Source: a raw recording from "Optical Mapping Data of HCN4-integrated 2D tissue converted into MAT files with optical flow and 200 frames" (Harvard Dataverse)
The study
Cultured 2D cardiac tissue described as HCN4-integrated (HCN4 is a pacemaker channel) was filmed with a high-speed camera, and the signals were processed in Matlab, including optical flow (not shown here). The project README lists neonatal rat ventricular cardiomyocytes and calcium imaging; both are inferred to apply here.

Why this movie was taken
It is one of 25 recordings in the collection, many apparently repeats of the same tissue. Code 0 is undocumented, perhaps dish or camera position; it is not confirmed that this position held living, labelled tissue. Grey level is the authors' normalised signal: brighter is inferred to mean higher calcium. It shows change over time, not anatomy or single cells. A 3 x 3 pixel spatial filter is listed, and the baseline was apparently removed by temporal filtering, so dips below baseline after bright phases can be artefacts. Fine grain and faint whole-field flicker are probably instrument noise. The 300 frames are each the mean of two stored frames (201-800 of 4,000); 164 x 164 pixels enlarged 2x, fixed contrast -0.4 to 1.0. Frame rate, scale, indicator, HCN4 cell location, and any pacing or drug are unknown.

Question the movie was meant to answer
Does the signal change across the field over time, and if so, where, when and in what pattern?

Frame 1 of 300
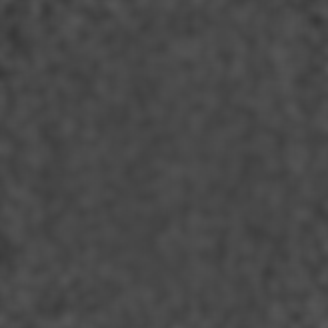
The system is inferred to be a sheet of neonatal rat ventricular cardiomyocytes, a tissue in which gap junctions normally join the cells into one excitable network. In such sheets, an action potential opens L-type calcium channels, the entering calcium triggers release from the sarcoplasmic reticulum through ryanodine receptors, and cytosolic calcium rises quickly, then falls more slowly as SERCA and the sodium-calcium exchanger clear it. Current passing through gap junctions excites the neighbours, so calcium release sweeps the sheet as a wave. HCN4 carries the inward "funny" current that helps pacemaker cells drift toward threshold, so adding it could give ventricular tissue a spontaneous trigger. The recording asks whether calcium rises here, where it begins and how it spreads.

At this moment no part of the field shows activation. The normalised signal sits close to zero nearly everywhere, with only weak, fine mottling that is probably noise, and there is no wavefront, focus or recovering tail. If living, labelled tissue is present, it is most simply in diastole, with calcium low and stores probably refilled between beats. Quiescent tissue, or a position without responsive cells, would look the same, and because the baseline was removed, this frame cannot reveal absolute resting calcium.

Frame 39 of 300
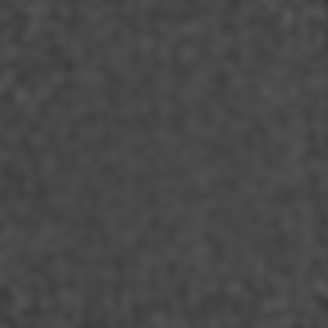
The tissue, if present and labelled, shows no calcium transient between frames 1 and 39, in any frame. The field mean stays within about 0.015 normalised units of zero, and the faint mottling rearranges every two or three frames without growing, persisting or travelling. A propagating wave would light neighbouring areas in sequence. Its slow tail might be lost, because the temporal filtering appears to flatten changes longer than about twelve frames, but its quick upstroke should survive.

The quiet stretch is compatible with a diastolic pause, with any HCN4 current nudging pacemaker cells toward threshold. That drift is electrical and would probably be invisible to a calcium signal until an action potential fired. Neonatal rat ventricular monolayers usually do not rest for long even without added HCN4: in one study 89% beat spontaneously during optical mapping, about every 0.6 s, and such cultures are described as having lost inward-rectifier current and resting depolarised (PMC3596330). Without a known frame rate, this pause cannot be compared with that interval. Silent cells or an unresponsive position remain equally possible.

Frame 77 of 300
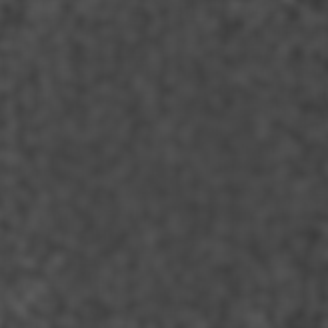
The tissue, if present and labelled, still fires no visible calcium transient between frames 39 and 77: the signal stays near zero, and no wavefront or decaying tail appears. One patch near a corner of the field is very slightly brighter at frame 77, but it is no stronger than the mottling that comes and goes elsewhere, so it cannot yet be called a focus. If it marked the start of a beat, calcium there should climb steeply and gap junctions should carry excitation into neighbouring cells in the frames that follow.

The silence now spans about a quarter of the recording. That makes rapid, repeated field-wide beating, or a re-entrant wave continuously circulating within the field, less likely, since either should have left some cells with raised calcium at the moments sampled. Slow pacing with long diastoles, quiescent cells and an unresponsive position all remain possible.

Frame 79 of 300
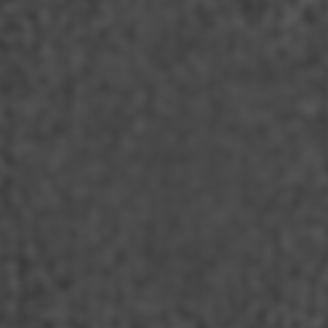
The tissue, if present and labelled, did not start a beat at the faintly brighter corner patch seen at frame 77. The signal there neither kept climbing nor spread: it had begun to rise at frame 76, broke up at frame 78 and dipped slightly below baseline by frame 79, while equally weak specks appeared and vanished elsewhere. The dip does not show calcium being pumped out below its resting level, since the temporal filtering tends to follow any short brightening, noise included, with an undershoot. For the same reason, the lack of a slow tail left by SERCA and the sodium-calcium exchanger counts for little.

The stronger argument is the missing recruitment: well-coupled neighbours should have fired in turn, and none did. The patch was most probably noise. A small, local calcium release that failed to trigger an action potential cannot be strictly excluded, but nothing here requires it.

No pacemaker site has therefore revealed itself, and the choice between a long diastole, silent cells and an unresponsive position stays open.

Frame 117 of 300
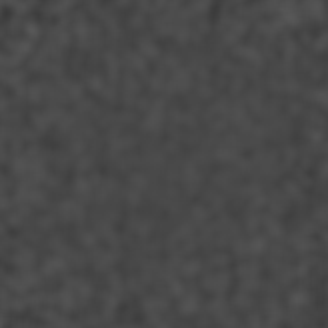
The tissue, if present and labelled, again raises no visible calcium transient between frames 79 and 117. The signal stays near zero everywhere, and even where it varied most, weak patches form and dissolve in new places without growing or recruiting neighbours.

The quiet now covers well over a third of the recording. If the cells are alive, their L-type channels and ryanodine receptors have probably not opened together in a sheet-wide beat, with no pacemaker drive, whether from HCN4 or elsewhere, seen to bring the sheet to threshold. That could mean a diastole longer than this stretch, too little HCN4 current, or too few pacemaker cells to supply the current a large coupled sheet drains away; in a model of human ventricle, one automatic cell could not drive even one coupled neighbour and at least six were needed (PMC4779510). A strong inward-rectifier brake is a weaker explanation here than in intact ventricle, because cultured neonatal monolayers are reported to lose that current (PMC3596330). These are guesses: an unlabelled or empty position would give the same flat record, and nothing yet separates them.

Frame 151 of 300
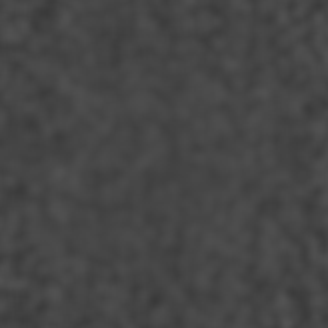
The tissue, if present and labelled, still raises no visible calcium transient between frames 117 and 151, so the silence now reaches the midpoint of the recording at every moment sampled. The field is very slightly dimmer at frame 151, but the shift is uniform and no larger than the usual flicker. It therefore gives no evidence that SERCA and the sodium-calcium exchanger are clearing calcium after a beat, which should follow a visible rise and, after a propagated wave, fade in the order the cells fired.

The mottling is somewhat stronger toward the margins than in the centre. Pacemaker cells clustered at an edge would make calcium climb repeatedly in one place and recruit neighbours, which is not seen; dimmer raw light at the margins, amplified by normalisation, is a more probable cause. This further weakens the case for the corner patch at frame 77 as a focus. Long diastole, silent cells and an unresponsive position remain unresolved.

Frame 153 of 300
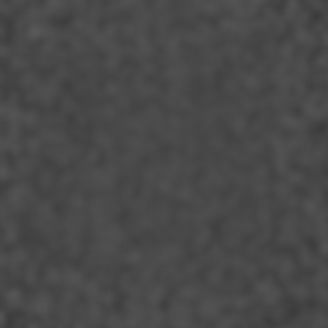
The tissue, if present and labelled, stays without a visible calcium transient through three consecutive frames, 151 to 153. The field regains a trace of brightness by frame 153, broadly together and within the usual flicker. That fits an instrumental cause for the slight dimming at frame 151 better than calcium clearance, since no beat preceded it. The quick rebound itself proves little, because the temporal filtering makes most swings reverse within a few frames.

Nor does the small rise look like the start of a beat. Cells firing from a pacemaker site should brighten there first and recruit neighbours through gap junctions, whereas here the weak patches rearrange from frame to frame, even where the signal varied most, with no front. A slow, nearly synchronous calcium rise is harder to judge: the filtering would largely flatten it, so neither its presence nor its absence can be read from this trace. Long diastole, silent cells and an unresponsive position remain unseparated.

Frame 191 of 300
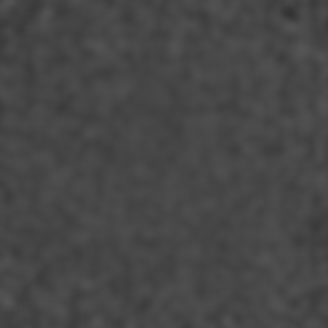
The tissue, if present and labelled, again shows no calcium transient between frames 153 and 191. The faint brightening at frame 153 peaked at frame 155, less than 0.01 normalised units above zero, and was gone by frame 156. The largest swing is a field-wide dip at frame 172 that turns into a similar rise by frame 174. All parts of the field go down and up together with no order of activation, and no rise came before the dip, so it is more like illumination flicker than cells releasing calcium and then clearing it through SERCA and the sodium-calcium exchanger. A truly slow, synchronous calcium rise cannot be excluded, because the temporal filtering would remove most of it.

A small spot near one corner dips below its surroundings at frame 191 after being slightly bright at frames 188 and 189. Bright-then-dark could suggest a brief release with a filtering undershoot, but the whole sequence is no larger than other mottling and recruits no neighbours, so it is probably noise.

The silence now spans nearly two-thirds of the recording. If living cells are here, no pacemaker drive, from HCN4 or elsewhere, has visibly recruited them; a long diastole, silent cells and an unresponsive position still look alike.

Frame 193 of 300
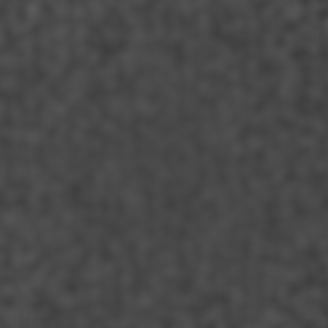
The tissue, if present and labelled, raises no visible calcium transient across the three consecutive frames 191 to 193, and the signal stays near zero throughout. The small dip near one corner at frame 191 is almost gone at frame 192 and slightly bright at frame 193. This quick swinging between bright and dark is how the mottling behaves across the field, with neighbouring tissue never joining in, so it is better read as filtered noise than as cells recovering from a beat.

Where the signal varied most, a few weak patches line up loosely at frame 192, but by frame 193 they have dissolved rather than advanced. Cells excited through gap junctions would have passed activation to their neighbours while their own calcium was still raised, so this is no wavefront. Nothing here shows HCN4 or any other drive bringing cells to threshold, and long diastole, silent cells and an unresponsive position remain unseparated.

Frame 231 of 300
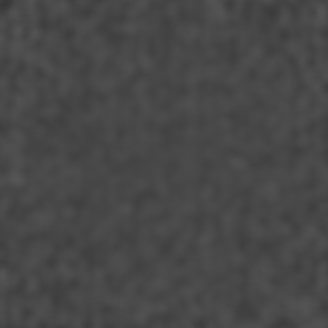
The tissue, if present and labelled, still raises no visible calcium transient between frames 193 and 231, so the silence now spans just over three-quarters of the recording at the moments sampled. The signal stays near zero. A tiny brighter spot at one margin at frame 218 is absent at the sampled moments on either side and recruits no neighbours, so it is probably noise rather than a pacemaker site firing.

Some activity could go unseen. Calcium sparks, brief releases from small ryanodine-receptor clusters, would probably be averaged away here, and baseline removal could hide a slow rise in resting calcium. The flat record therefore argues against visible, propagated beats, not against all calcium handling. Raw fluorescence could show whether dye-loaded tissue is present, and a response to a pacing stimulus could distinguish excitable cells lacking a trigger from unresponsive ones. This movie alone cannot separate a long diastole, silent cells and an unresponsive position.

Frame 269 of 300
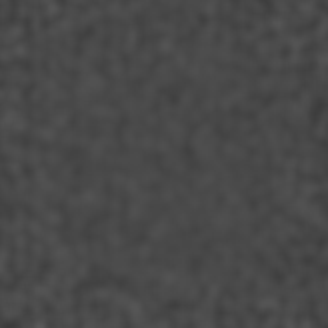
The tissue, if present and labelled, again raises no visible calcium transient between frames 231 and 269, so the silence covers nearly nine-tenths of the recording. The strongest local brightening so far comes at one corner at frames 237 and 238, reaching about 0.06 to 0.09 normalised units while the whole field also flickers slightly bright. If cells there had fired, gap junctions should have carried excitation into their neighbours; instead the patch has almost faded by frame 239 and dipped by frame 240, and nothing advances from it. It lies where the mottling is strongest, so it is probably noise added to flicker, though a brief local release that failed to spread cannot be excluded.

A faint curved band lies near one margin at frame 269. An arc deserves a second look, because cells firing from a pacemaker site pass excitation outward and can form a curved front. This one is no stronger than the mottling elsewhere, however, and encloses no region of raised calcium, although cells just behind a real front should still be bright. It is probably a chance alignment of noise; a wave would have to expand in the next frames. Long diastole, silent cells and an unresponsive position remain unseparated.

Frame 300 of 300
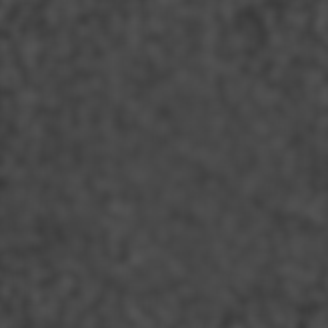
The tissue, if present and labelled, ends the movie as it began, with no visible calcium transient between frames 269 and 300. The curved band at frame 269 fades at frame 270 and is gone by frame 271 without expanding, so it was not a front of cells exciting their neighbours. At frame 288 the whole field brightens more than at any other moment, but only by about 0.02 normalised units, everywhere together and back to zero within two frames: flicker rather than a beat spreading from cell to cell. A faint dark arc near one corner at frame 300 follows a slight brightening there at frames 297 and 298; both are as weak as the mottling and recruit no neighbours, so they are probably noise rather than a release and its recovery.

The answer for this stretch is therefore negative: in no frame does a pacemaker site visibly fire or a wave cross the sheet. Any HCN4 current present did not visibly drive the cells to threshold. This does not show that HCN4 is absent or ineffective, because the movie covers only 600 of 4,000 stored frames and beats could lie outside it. A long diastole, silent cells and an unresponsive position remain unseparated.

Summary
The system is inferred to be a sheet of neonatal rat ventricular cardiomyocytes, though living, labelled tissue is not confirmed here. In such sheets, an action potential opens L-type calcium channels, ryanodine receptors release stored calcium, and SERCA and the sodium-calcium exchanger clear it more slowly. Gap junctions carry excitation to neighbours, so a beat crosses the sheet as a calcium wave. HCN4's inward current could bring pacemaker cells to threshold, against the electrical load of coupled neighbours and whatever inward-rectifier current the cultured cells retain.

No step of that cycle became visible. The field mean stayed within 0.02 normalised units of zero in all 300 frames. The candidates failed: a faint corner patch (frame 77) broke up by frame 79, a stronger one at another corner (frame 238) had almost faded by frame 239, and a curved band (frame 269) was gone by frame 271, none recruiting neighbours. Field-wide swings at frames 151 to 155, 172 to 174 and 288 came everywhere together and reversed within a few frames. All were probably noise or flicker. The cells, if present, were in a long diastole, silent or unresponsive.

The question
The signal changes only as weak mottling that rearranges every two or three frames and as slight field-wide flicker. It has no reproducible origin, direction or travelling order. For visible, quick, propagated beats the answer is negative across every frame: an artificial wave of only 0.03 normalised units, added to the movie as a test, stood out clearly, and nothing comparable is present. Slow calcium changes are a different matter, because the temporal filtering appears to remove most of anything lasting longer than about twelve frames; a gradual rise, or the slow tail of a transient, could be hidden. Three other recordings with the same file code show the same noise level and no wave either. The movie cannot say why the field is quiet, because a long diastole, silent cells and an unlabelled or empty position would look the same. It also gives no test of whether HCN4 works.

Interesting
1. No visible beat accompanies the reported HCN4 integration, although neonatal rat ventricular monolayers usually beat without it: 89% did so in one optical-mapping study, about every 0.6 s (PMC3596330). The film may be shorter than one beat interval, the position may be empty or unlabelled, or the cells may be silenced or uncoupled from their pacemakers. Confidence is high that no quick wave is visible, but low for any cause. The frame rate and the remaining stored frames would test the first, raw fluorescence the second, and pacing with voltage imaging, with and without an HCN blocker such as ivabradine, the third.

2. The mottling is nearly twice as strong toward the margins as at the centre, in a ring-like pattern almost identical in three other recordings. Dimmer illumination amplified by normalisation is the most probable cause; sparser or less well loaded cells at the edge of one repeatedly filmed dish are less likely. Confidence in a biological cause is very low. Raw intensity maps and a cell-free dish would separate these.

3. The corner patches at frames 77 and 238 could be local calcium releases that failed to recruit neighbours. Confidence is very low, since both lie where the noise is strongest and specks of similar strength came and went elsewhere. Repeat recordings could show whether either site recurs more often than chance, and higher-magnification imaging with and without ryanodine-receptor block could test for local release.

